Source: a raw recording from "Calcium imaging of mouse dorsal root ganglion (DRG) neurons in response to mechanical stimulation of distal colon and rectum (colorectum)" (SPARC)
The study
The authors remove the mouse colorectum with its spinal nerves and T12 to S1 DRGs still attached, keep them in warm Krebs solution, stimulate the colorectum mechanically (distension, mucosal shear) and then chemically, and image one whole DRG at a time to find which neurons respond and where they lie.

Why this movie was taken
It is one of many recordings in a survey of ganglia, mice and stimuli, not chosen for its content. It shows the T12 DRG of mouse 20200329 (female, 18.5 weeks, zymosan group). The stimulus, read from the file name, is fluid flow along the colorectal lining; its onset is not recorded. VGLUT2 sensory neurons express GCaMP6f (brighter when calcium rises); only a small share of them serve the colon. Top: widefield fluorescence, reduced in size. Bottom: same field, aligned, each spot's rise over baseline relative to its surroundings (black none, white 4%), lightly smoothed. It hides field-wide changes and can light up with movement, focus shifts or debris; rings or crescents are probably dust. 175 frames, 0 to 34.8 s, one kept in 12, so brief events can be missed. Scale not recorded.

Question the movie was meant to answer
Does calcium change in any neurons of this ganglion during the recording, and if so where and when?

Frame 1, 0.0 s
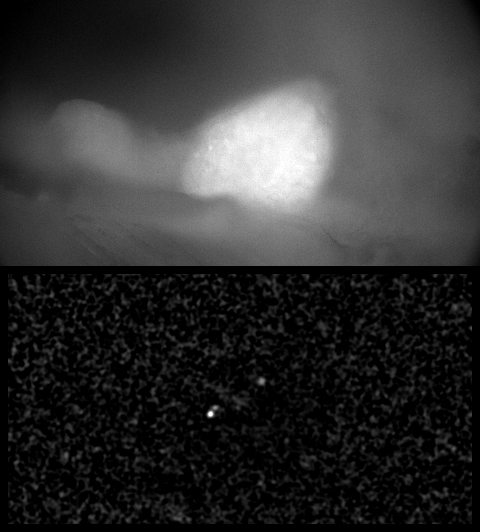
This T12 dorsal root ganglion packs together sensory neuron cell bodies, each with one axon branch to the periphery and another toward the spinal cord. It is the bright, tapered mass, joined to a dimmer strand of tissue that is probably its nerve or root. Fluid shear on the colorectal lining can open mechanically sensitive channels in afferent endings, directly or through epithelial signals. If spikes invade the soma, voltage-gated channels admit calcium and GCaMP6f brightens, then fades over roughly a second as calcium is cleared. Few T12 neurons serve the colon, so any response should be sparse. In other work, intracolonic zymosan sensitises colorectal afferents, but one ganglion cannot test that.

Calcium already appears raised in a few cells at the start. One compact, soma-like spot near the ganglion's narrow end, among small bright cell bodies, is at or near the 4% ceiling; a fainter spot touches it, and another lies farther into the ganglion. The rest stays near noise, though a rise shared by all neurons would be hidden. These cells may be firing spontaneously, already responding to flow, or recovering from earlier activity. Their time course must separate calcium transients from movement, and the unknown stimulus onset leaves the cause open.

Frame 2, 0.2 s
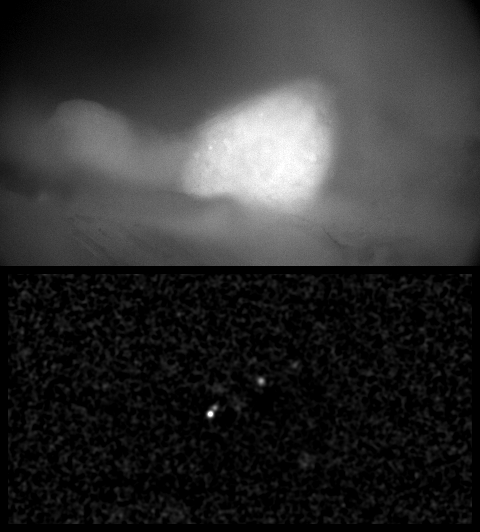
The same three cells still read above baseline 0.2 s later and have not moved relative to their neighbours. The processed view blends neighbouring frames, but the cells also stand out in the raw fluorescence of both frames, so these signals are not single-frame noise. The brightest soma, near the narrow end, stays at or near the display ceiling, which hides its true size, roughly 8 to 9% over its surroundings. Its fainter neighbour is slightly weaker, and the cell farther into the ganglion is perhaps slightly brighter. If this is calcium, holding steady this briefly fits either continued firing or the slow tail of an earlier burst, because somatic calcium and GCaMP6f usually take longer than this to decay.

Small cell bodies elsewhere in the ganglion do not become crisper, so a shared focus shift is not needed to explain these cells. A faint spot toward the wide end and a diffuse patch near the lower margin are barely above the noise, too weak to call new responders. Nothing yet ties any of these cells to the flow.

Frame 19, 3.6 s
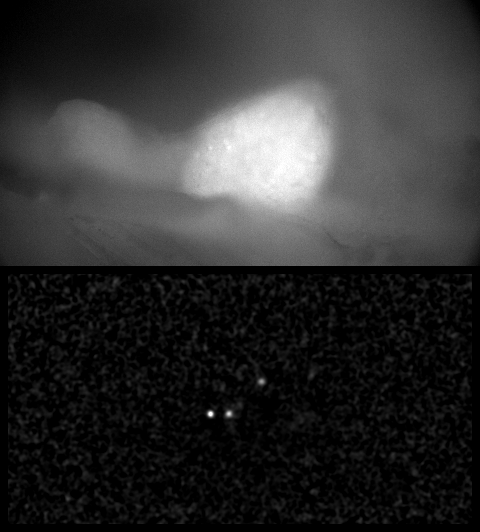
A neuron that was quiet at the start has now raised its calcium. It lies near the narrow end, a short way into the ganglion from the brightest soma. It is first distinct at about 3.0 s and clearly stronger by 3.6 s, and the compact, soma-sized signal stays in one place. A climb over more than half a second suggests several spikes adding calcium faster than the cell clears it, rather than one isolated spike, though the firing itself is not seen.

Meanwhile the faint neighbour touching the brightest soma fades away over about 2 to 3 s, as expected if its firing had stopped and pumps were removing calcium. The deeper cell rises further to a peak at about 1.4 s and then begins a gentle fall, so it was still gaining calcium after the recording began. The brightest soma holds at roughly 8 to 11% until about 3.2 s, which favours continued firing over the slow tail I allowed earlier. Nearby cells changing in opposite directions argue against a shared focus shift or movement. Whether flow triggered the new response remains unknown.

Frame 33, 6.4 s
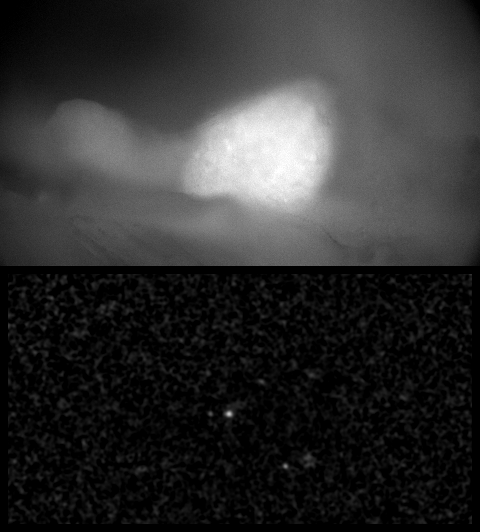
Activity is passing from one set of neurons to another, each on its own schedule, with several cells overlapping on the way. The brightest soma starts to dim at about 3.4 to 3.6 s, pauses near 5.0 s and then falls to about a quarter of the display ceiling by 6.4 s, while its later-starting neighbour climbs until about 5.2 s and is now the strongest cell. The first has probably slowed and then stopped firing, so extrusion and uptake of calcium outpace entry; the second probably kept firing longer. The first cell's fall is slower than the one-second decay I gave at the start, and the pause suggests that tapering firing, not only a large calcium load, stretches it.

The deeper cell has faded to about a third of its peak. A small spot toward the wide end rises from 3.4 s, is strongest at about 5.2 s and drops to half by 6.0 s, where it lingers. Around 5 s these four cells are therefore raised together. Another spot near the lower margin is distinct by 5.8 s, peaks near 6.2 s and persists more weakly. The diffuse patch beside it is too faint to call a neuron. Such staggered timing favours independent calcium transients over movement, but does not identify flow as their cause.

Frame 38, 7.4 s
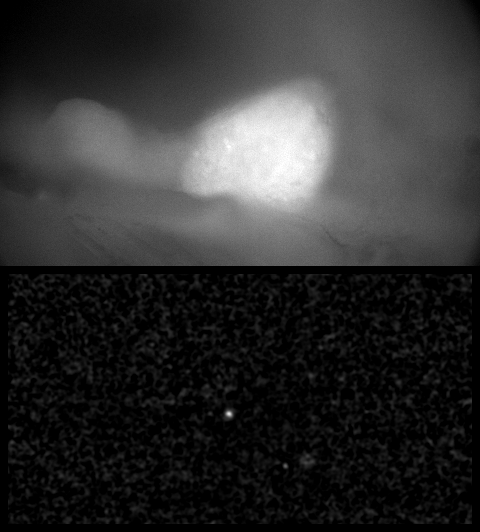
The later-starting neuron near the narrow end keeps its calcium high, while the original brightest soma sinks close to the noise. More than four seconds of raised calcium means entry is still nearly matching clearance, most likely through continued spiking. The signal sags slightly after its peak near 5.2 s and edges up again from about 6.8 s, but the field steps by a fraction of a soma at 6.8 to 7.0 s and the raw gain is within noise, so I do not read the small gain as a new burst.

The small spot near the lower margin dips and partly recovers while slowly weakening, consistent with a calcium load being cleared with a little further entry. The small wide-end spot lingers at about half its peak, and the deeper trace is nearly lost. The patch beside the lower-margin spot stays diffuse and partly ring-like, without a compact soma-like core, which makes dust or an optical effect more likely than a neuron. Activity has narrowed to one strong cell and a few weak ones, and no new responder joins, so a link to flow is still unproven.

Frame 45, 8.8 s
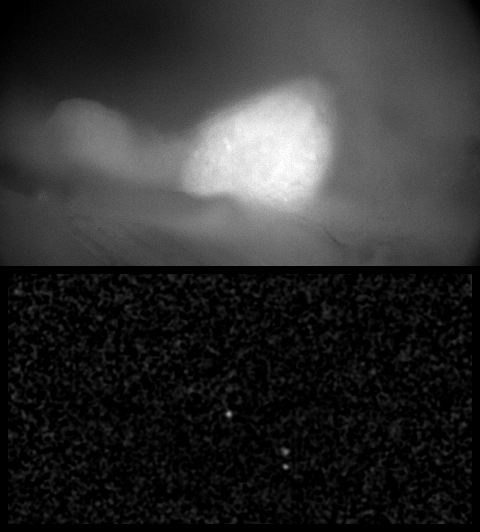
Activity is shifting again, toward the lower margin of the ganglion. The strong neuron near the narrow end has lost about a third of its signal since 7.4 s, ending its long plateau. It has probably slowed its firing, so clearance now exceeds entry, although it is still clearly above baseline.

The small cell at the lower margin, down to a little over half of its earlier peak at 7.8 to 8.0 s, brightens again by 8.4 s and holds. The load I described was therefore not its last, and a second burst of spikes is the simplest explanation. A neuron deeper into the ganglion, about two to three soma-widths away, appears by 8.6 s and strengthens by 8.8 s. Its closeness to the first need not mean coupling, since both could share an input or fire independently.

The ring-like patch disappears. Other small somata keep the same contrast and the field is still during these rises, so refocusing or movement is an unlikely cause of the two gains. A link to flow remains open.

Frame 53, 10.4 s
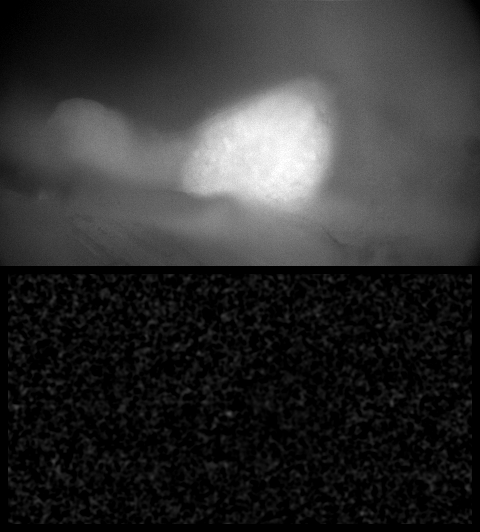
The ganglion is falling quiet, and no new neuron takes over from the fading cells. The neuron near the narrow end holds until about 9.2 s, then declines, and by 10.4 s is at about a third of its peak. Such a fall over seconds resembles that of the first strong soma, and fits calcium pumps and uptake clearing a large load as firing tapers off.

The two lower-margin signals behave differently: the deeper one peaks at about 9.0 s, both weaken by 9.4 to 9.6 s, and both are faint by 10.0 s and essentially gone by 10.4 s. Short bursts ending in both cells would do this, since small loads clear quickly. Small somata that are not active keep their contrast throughout, so defocus does not explain the paired rise and fall. Their near-simultaneous end could reflect a shared input or chance. None of this activity is yet tied to flow.

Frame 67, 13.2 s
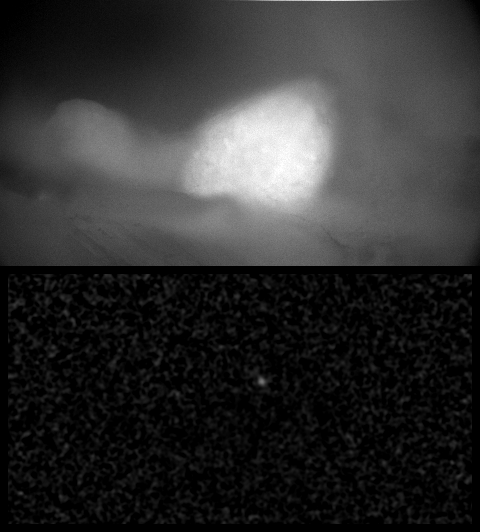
The ganglion passes through a quiet spell, then a single neuron raises its calcium again. The narrow-end cell completes its slow decline and is lost in the noise by 11.4 to 11.6 s, as expected once clearance has removed most of its calcium load. No distinct signal remains until about 12.2 s, although small or field-wide changes could go undetected.

By 12.8 s a compact, soma-sized signal is clear about midway along the ganglion, near the margin opposite the lower-margin pair, and it is near its maximum at 13.2 s. It lies exactly where the deeper cell was already raised at the start of the recording, so this is most likely that neuron's second response, after about four seconds at baseline. Rising over about a second and then persisting fits a short burst of spikes admitting calcium, though the spikes themselves are not seen. The field shifts back slightly at about 11 s, before this rise, and only this one soma changes, so a calcium transient is more likely than movement. One cell starting again alone after a lull could be spontaneous or flow-evoked; timing cannot decide.

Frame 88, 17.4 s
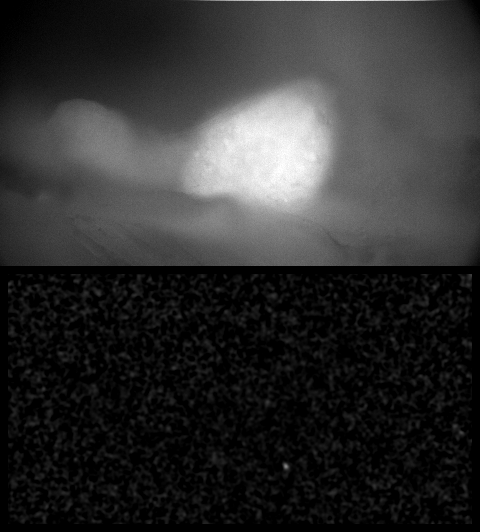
The mid-ganglion neuron ends its response, flickers on once more, and the signal returns at the lower margin. The mid-ganglion cell weakens from 14.0 s and is almost lost by 15.2 s, then shows a smaller rise at the same spot that peaks near 16.4 s and is gone by about 17.2 s. Each fall takes about 1 to 2 s, faster than those of the two strong narrow-end cells, and suggests a smaller calcium load, probably from a short burst of spikes, cleared without much further entry. The second, weaker hump would fit a few more spikes.

The lower-margin spot is weak from about 15 s, compact by 16.8 s and brighter at 17.4 s, at the same site as at 6 and 8.4 s and over a small bright soma. One neuron firing in repeated bursts is the simplest explanation. Inactive small somata keep their contrast throughout, so refocusing does not account for the gain. Recurrence at one site does not establish rhythmic firing, or a response to flow.

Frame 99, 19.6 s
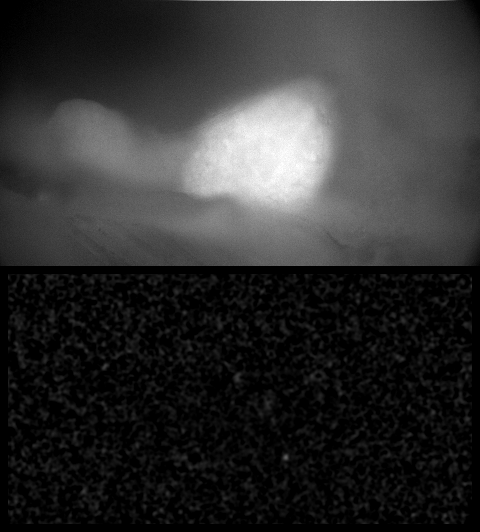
The lower-margin neuron's calcium returns close to baseline, and a different neuron just deeper into the ganglion then becomes active. The first signal peaks at about 17.6 s, falls to roughly half and pauses there until 18.8 s, then is lost by about 19.4 s, as expected if firing thinned out, then stopped, and pumps cleared the load. Inactive small somata keep their contrast over this period, so defocus is an unlikely cause of the fall.

At 19.6 s a compact spot appears one to two soma-widths deeper, while the ganglion outline has not moved. It lies between the marginal cell and the deeper neighbour seen at 8.8 s, so it is probably a third neuron in this cluster. One frame alone cannot confirm a response.

A weak signal near the opposite margin jumps up at about 18.6 s, when the field is still, and becomes crescent-shaped; a ring appears farther toward the wide end. Dust, debris or movement at the ganglion's edge explains these better than neurons. Nothing here links the activity to flow.

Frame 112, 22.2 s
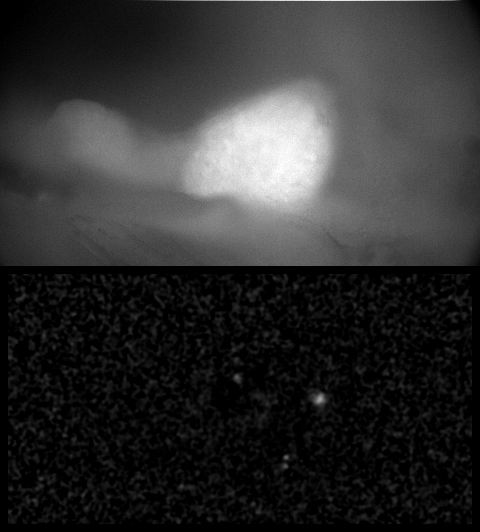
The deeper lower-margin neuron completes a real calcium transient, confirming the tentative call at 19.6 s. It peaks near the display ceiling at about 20.4 s, falls slowly at first and then faster from 21.4 s, and is below half by 22.2 s. A short burst of spikes followed by calcium clearance fits this. As it fades, a second compact spot appears beside it, closer to the margin, at 21.8 to 22.2 s. It sits at the site of the cell active near 17 s, and seeing both at once shows two separate neurons rather than one displaced soma.

A new, stronger source appears near the wide end, faint at about 21.2 s and rising sharply between 21.8 and 22.2 s. Its broader spread suggests a larger soma or one below focus; tissue movement is unlikely, because the field is still and the deeper lower-margin cell dims meanwhile.

The weak signal near the opposite margin has stayed at a similar level since its jump at 18.6 s. A burst of spikes should have begun to decay by now, so it remains more like an edge or debris effect than a neuron, though sustained calcium is possible. The cause of these staggered onsets remains unknown.

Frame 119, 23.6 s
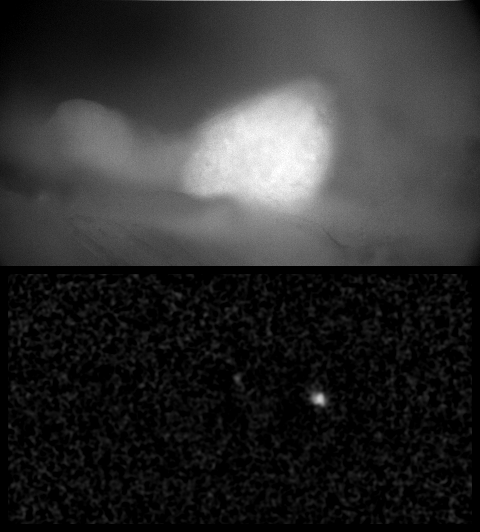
The neuron near the wide end completes its rapid calcium rise and begins to recover, while the lower-margin pair falls silent. The wide-end signal peaks near the display ceiling at about 22.6 s, then dims only slightly and is still strong at 23.6 s. This fast rise and slow start to the fall fit a burst of spikes followed by sparser firing, so that continued entry offsets part of the clearance; a large calcium load could look similar. Its bright core and faint halo stay in one place, which favours a soma with scattered light around it over tissue movement.

The marginal cell of the lower pair halves by 22.6 s and leaves only a faint trace until about 23.2 s, so its whole rise lasts about a second and a half, suggesting only a few spikes. Its deeper neighbour is lost by about the same time. The weak signal near the opposite margin persists and dims slightly; its identity is still uncertain. No new cell joins, and a link to flow remains untested.

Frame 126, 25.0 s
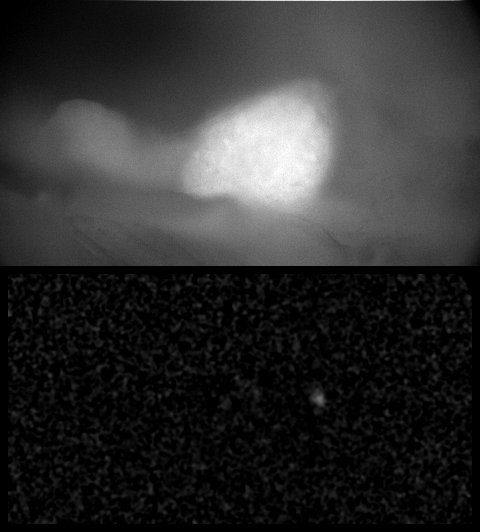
The wide-end neuron now moves into clear recovery, and no other cell takes over. Its calcium signal holds nearly steady to 24.0 s, then falls from 24.2 to 24.4 s to roughly half its earlier strength by 25.0 s, still well above noise. This plateau followed by a faster fall supports the idea that some firing continued after the peak and has now stopped or thinned out, letting pumps and uptake outpace calcium entry. A full recovery is not yet visible, but its course already resembles the slow declines of the two strong narrow-end cells more than the brief mid-ganglion transient.

The weak signal near the opposite margin sags gently to about half of its level at 23 s, but does not return to its earlier baseline. It does not share the wide-end cell's sharper step, and inactive somata keep their contrast, so a focus change is not needed to explain the neuron's fall. Diffuse mid-ganglion patches are too faint to call neurons.

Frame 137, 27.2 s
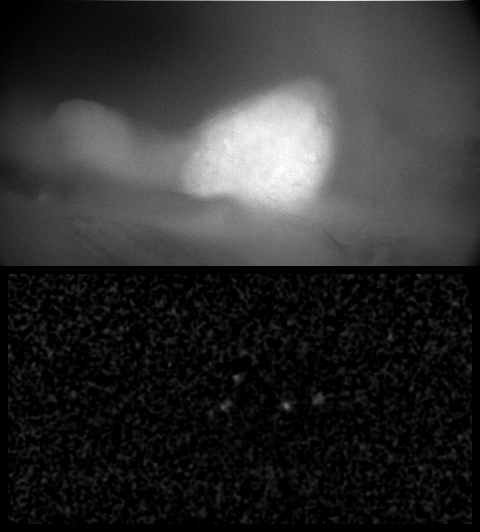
Activity spreads again as the wide-end neuron recovers, with two other neurons starting in turn. The wide-end cell's calcium keeps falling slowly and is weak by 27.2 s, so its recovery takes over four seconds, consistent with a large load or tapering firing.

A neuron in the narrower half, away from the margins, is distinct by 25.4 s, peaks at about 25.6 s, then declines gradually: probably a short burst followed by clearance. It lies where I dismissed a diffuse patch at 25.0 s, which now looks like its onset. Another neuron, between it and the wide-end cell, is weak at 26.0 s, clear by 26.8 s and strongest at 27.2 s. Its rise while two others fall argues for separate calcium transients over a shared focus change.

The weak spot at the upper margin, the same one that jumped up at 18.6 s, regains some strength from about 26 s without ever having returned to baseline. It sits at the ganglion's edge beside an unusually dark patch, so movement or debris at the edge may explain it. The role of flow remains undetermined.

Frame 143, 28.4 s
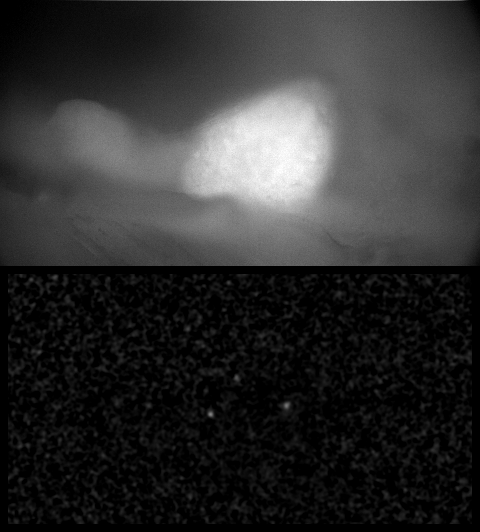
A neuron near the narrow end raises its calcium again while two other responders finish recovering. Its compact signal is faint at 27.2 s, distinct by 27.8 s and strongest at about 28.2 to 28.4 s, as a short burst of spikes would produce. It lies at the site of the brightest soma of the first seconds, so this is most likely that cell firing again, at well under half of its earlier strength, after nearly twenty quiet seconds.

The wide-end neuron sinks into noise by about 28.2 s, more than five seconds after its peak, and the narrower-half cell is also nearly lost; inactive somata keep their contrast, so blur need not hasten either ending. The neuron between them stays high, strongest around 27.8 s and only slightly dimmer since, so some calcium entry probably continues.

The upper-margin spot persists at a similar level while its dark neighbour fades. A signal that jumps up and then neither decays nor fires again remains hard to read as a neuron's spiking. Flow's role stays open.

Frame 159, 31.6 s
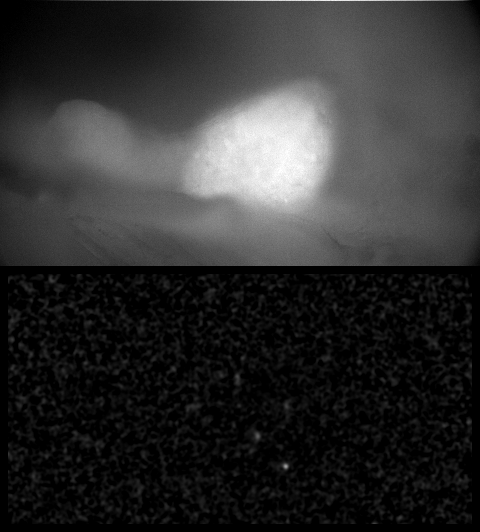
The neurons active near 28 s clear their calcium, and two other sites then brighten together. The narrow-end neuron fades first: weaker by 29.0 s and almost lost by 30.0 s, a fall of 1 to 2 s like the brief mid-ganglion transient, which suggests a small load from a short burst. The neuron between the wide-end and narrower-half cells falls much more slowly, to about two thirds of its peak by 30.0 s and about half by 31.6 s, so low-rate firing probably still feeds it calcium.

From about 31.2 s a compact signal returns at the lower margin, at the small soma active around 6, 8.4, 17 and 22 s, and by 31.6 s a weaker one appears well inside the ganglion. Repeated bursting in the marginal neuron is the simplest reading. Inactive small somata keep their contrast and the field only creeps by a small fraction of a soma, so refocusing or movement is an unlikely cause of both gains.

The upper-margin spot is little changed in strength but looks stretched along the edge, which again suits an edge effect better than a neuron. Flow's role remains open.

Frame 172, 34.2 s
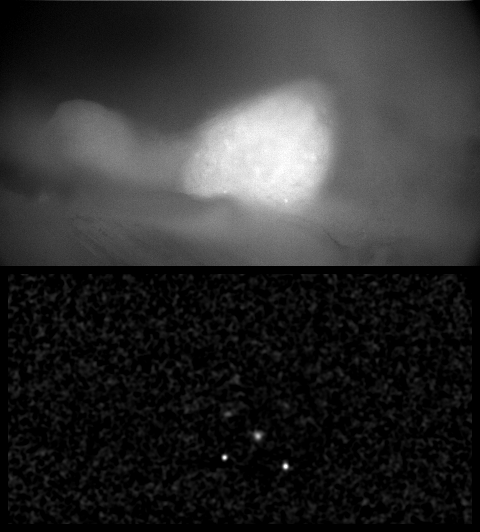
Three neurons now hold strongly raised calcium together, the closest to a joint response since about 5 s, when four cells were raised at once. The lower-margin neuron climbs to near the display ceiling by about 32.4 s and stays there, and its soma also stands out in the raw image. More than two seconds of high calcium suggests continued spiking. The inner signal strengthens by 32.4 s and then holds; its soft halo fits a deeper or out-of-focus soma.

A third neuron, farther along the same margin toward the dimmer strand, is faint at 32.0 s, distinct by 32.4 s, dips at 33.4 s and then rises to its strongest at 34.2 s. Two bursts, with partial clearance between them, would produce this. Its dip is not shared by the other two, and inactive somata keep their contrast, so these are separate calcium rises rather than refocusing.

The neuron between the wide-end and narrower-half cells is still faintly raised. The upper-margin spot weakens slightly, and a weak inner patch at 34.2 s is too new to call a neuron. Overlap could reflect shared input or chance; flow's role is still unproven.

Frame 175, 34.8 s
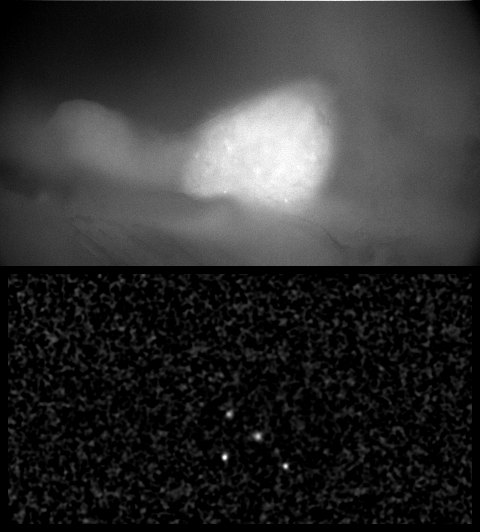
A fourth neuron joins the three already active, so the recording ends with its strongest overlap of raised calcium. The inner patch I left uncalled at 34.2 s strengthens at each step and is compact by 34.8 s, over a small bright soma in the narrower half. It is the site of the neuron that held its calcium high from about 3 to 11 s, so the same cell is probably active again after more than twenty quiet seconds. The steady gain suggests spikes adding calcium faster than the cell clears it, and other small somata do not sharpen with it.

The lower-margin neuron dims slightly, perhaps as its firing slows. The inner neuron and the one toward the strand stay high, so neither recovery is seen.

Calcium does therefore change in this ganglion: sparsely, in scattered neurons, mostly in staggered transients lasting about one to several seconds, and more than once in at least four of them. The late overlap could reflect flow reaching several afferents, or chance spontaneous firing; four cells were also raised together near 5 s, and without the stimulus onset the movie cannot decide.

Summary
The T12 ganglion holds sensory neuron cell bodies. Spikes reaching a soma probably open voltage-gated calcium channels, brightening GCaMP6f until pumps and uptake clear the calcium. Three cells were raised at the start: the brightest soma near the narrow end, a faint cell touching it, and one mid-ganglion cell. A neighbour rose from about 3.0 s, held a plateau and faded by 11.4 s; near 5 s four cells were raised together. A lower-margin cell signalled from 5 to 10 s, with peaks near 6 and 8.4 s. After a lull, the mid-ganglion cell responded again at 12.2 to 15 s and weakly near 16.4 s. The lower-margin cell returned near 17 s and 22 s, a deeper neighbour peaked near 20.4 s and a wide-end neuron at 22.6 s. Two inner neurons followed at 25 to 28 s, one of them staying weakly raised almost to the end, and the brightest soma of the start was active again near 28.3 s. By 34.8 s four cells were raised together, the strongest overlap: the lower-margin cell, the 3 to 11 s neuron and two new sites. Activity was thus sparse, scattered and mostly staggered, with transients of about one to several seconds.

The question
Yes, calcium changes in about thirteen compact, scattered sites, but the movie answers only partly. The strongest evidence is the two narrow-end neurons (0 to 8 s and 3.0 to 11.4 s), the mid-ganglion cell (0 to 8 s and 12.2 to 15 s), the deeper lower-margin cell (19.6 to 22.2 s), the wide-end cell (21.4 to 28 s) and the late group (31.0 to 34.8 s). These signals stay in place and rise or fall independently, while inactive somata keep a steady contrast, so refocusing does not explain them. The field steps by a fraction of a soma near 7 and 11 s, away from the main onsets. Least certain is the upper-margin crescent, which jumps up at 18.6 s and then stays raised to the end without a transient's decay; it is probably an edge or debris effect.

No response can be assigned to flow. Its onset is unknown and field-wide changes are hidden. Three other recordings of this ganglion, two probably of distension and one of flow, show similar scattered, staggered activity with four or five cells raised at most. Nine of the thirteen sites are active again in at least one of them. That weakens any reading of these cells, or of the late overlap, as specific to flow, although none of those recordings is known to be unstimulated. Tracing also places the mouse colorectal supply mainly at T13 to L1 and L5 to S1 (PMC6513768), so T12 is at its edge and some active cells may serve other tissues.

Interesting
1. The same neurons seem to be active repeatedly: the brightest soma at 0 and 28 s, its neighbour at 3 and 34 s, the mid-ganglion cell at 0, 12 and 16 s, and the lower-margin cell at least four times. I am confident of the shared sites, less so of the cause, which could be ongoing spontaneous bursting or repeated drive from the gut. In other work, inflammation raised the share of spontaneously active DRG neurons, and lidocaine on the nerve silenced them (PMC11017743). Matched recordings without flow, and lidocaine between gut and ganglion, would test it.

2. Three closely spaced lower-margin cells are active at different times, two of them together near 9 s and another two near 22 s. In other work, colonic inflammation in mice increases gap-junction coupling among satellite glia and contributes to the hyperexcitability of colon-projecting DRG neurons (PMC4602093), but shared input or chance is equally possible here. My confidence is low. A gap-junction blocker, and comparison with saline mice, would test it.

3. Some neurons stay raised for several seconds, while others recover within one or two. This may reflect different afferent classes, firing patterns or calcium clearance. I am confident that durations differ, but unsure why. Full-rate imaging with soma or axon recordings, then marker staining, could separate these.

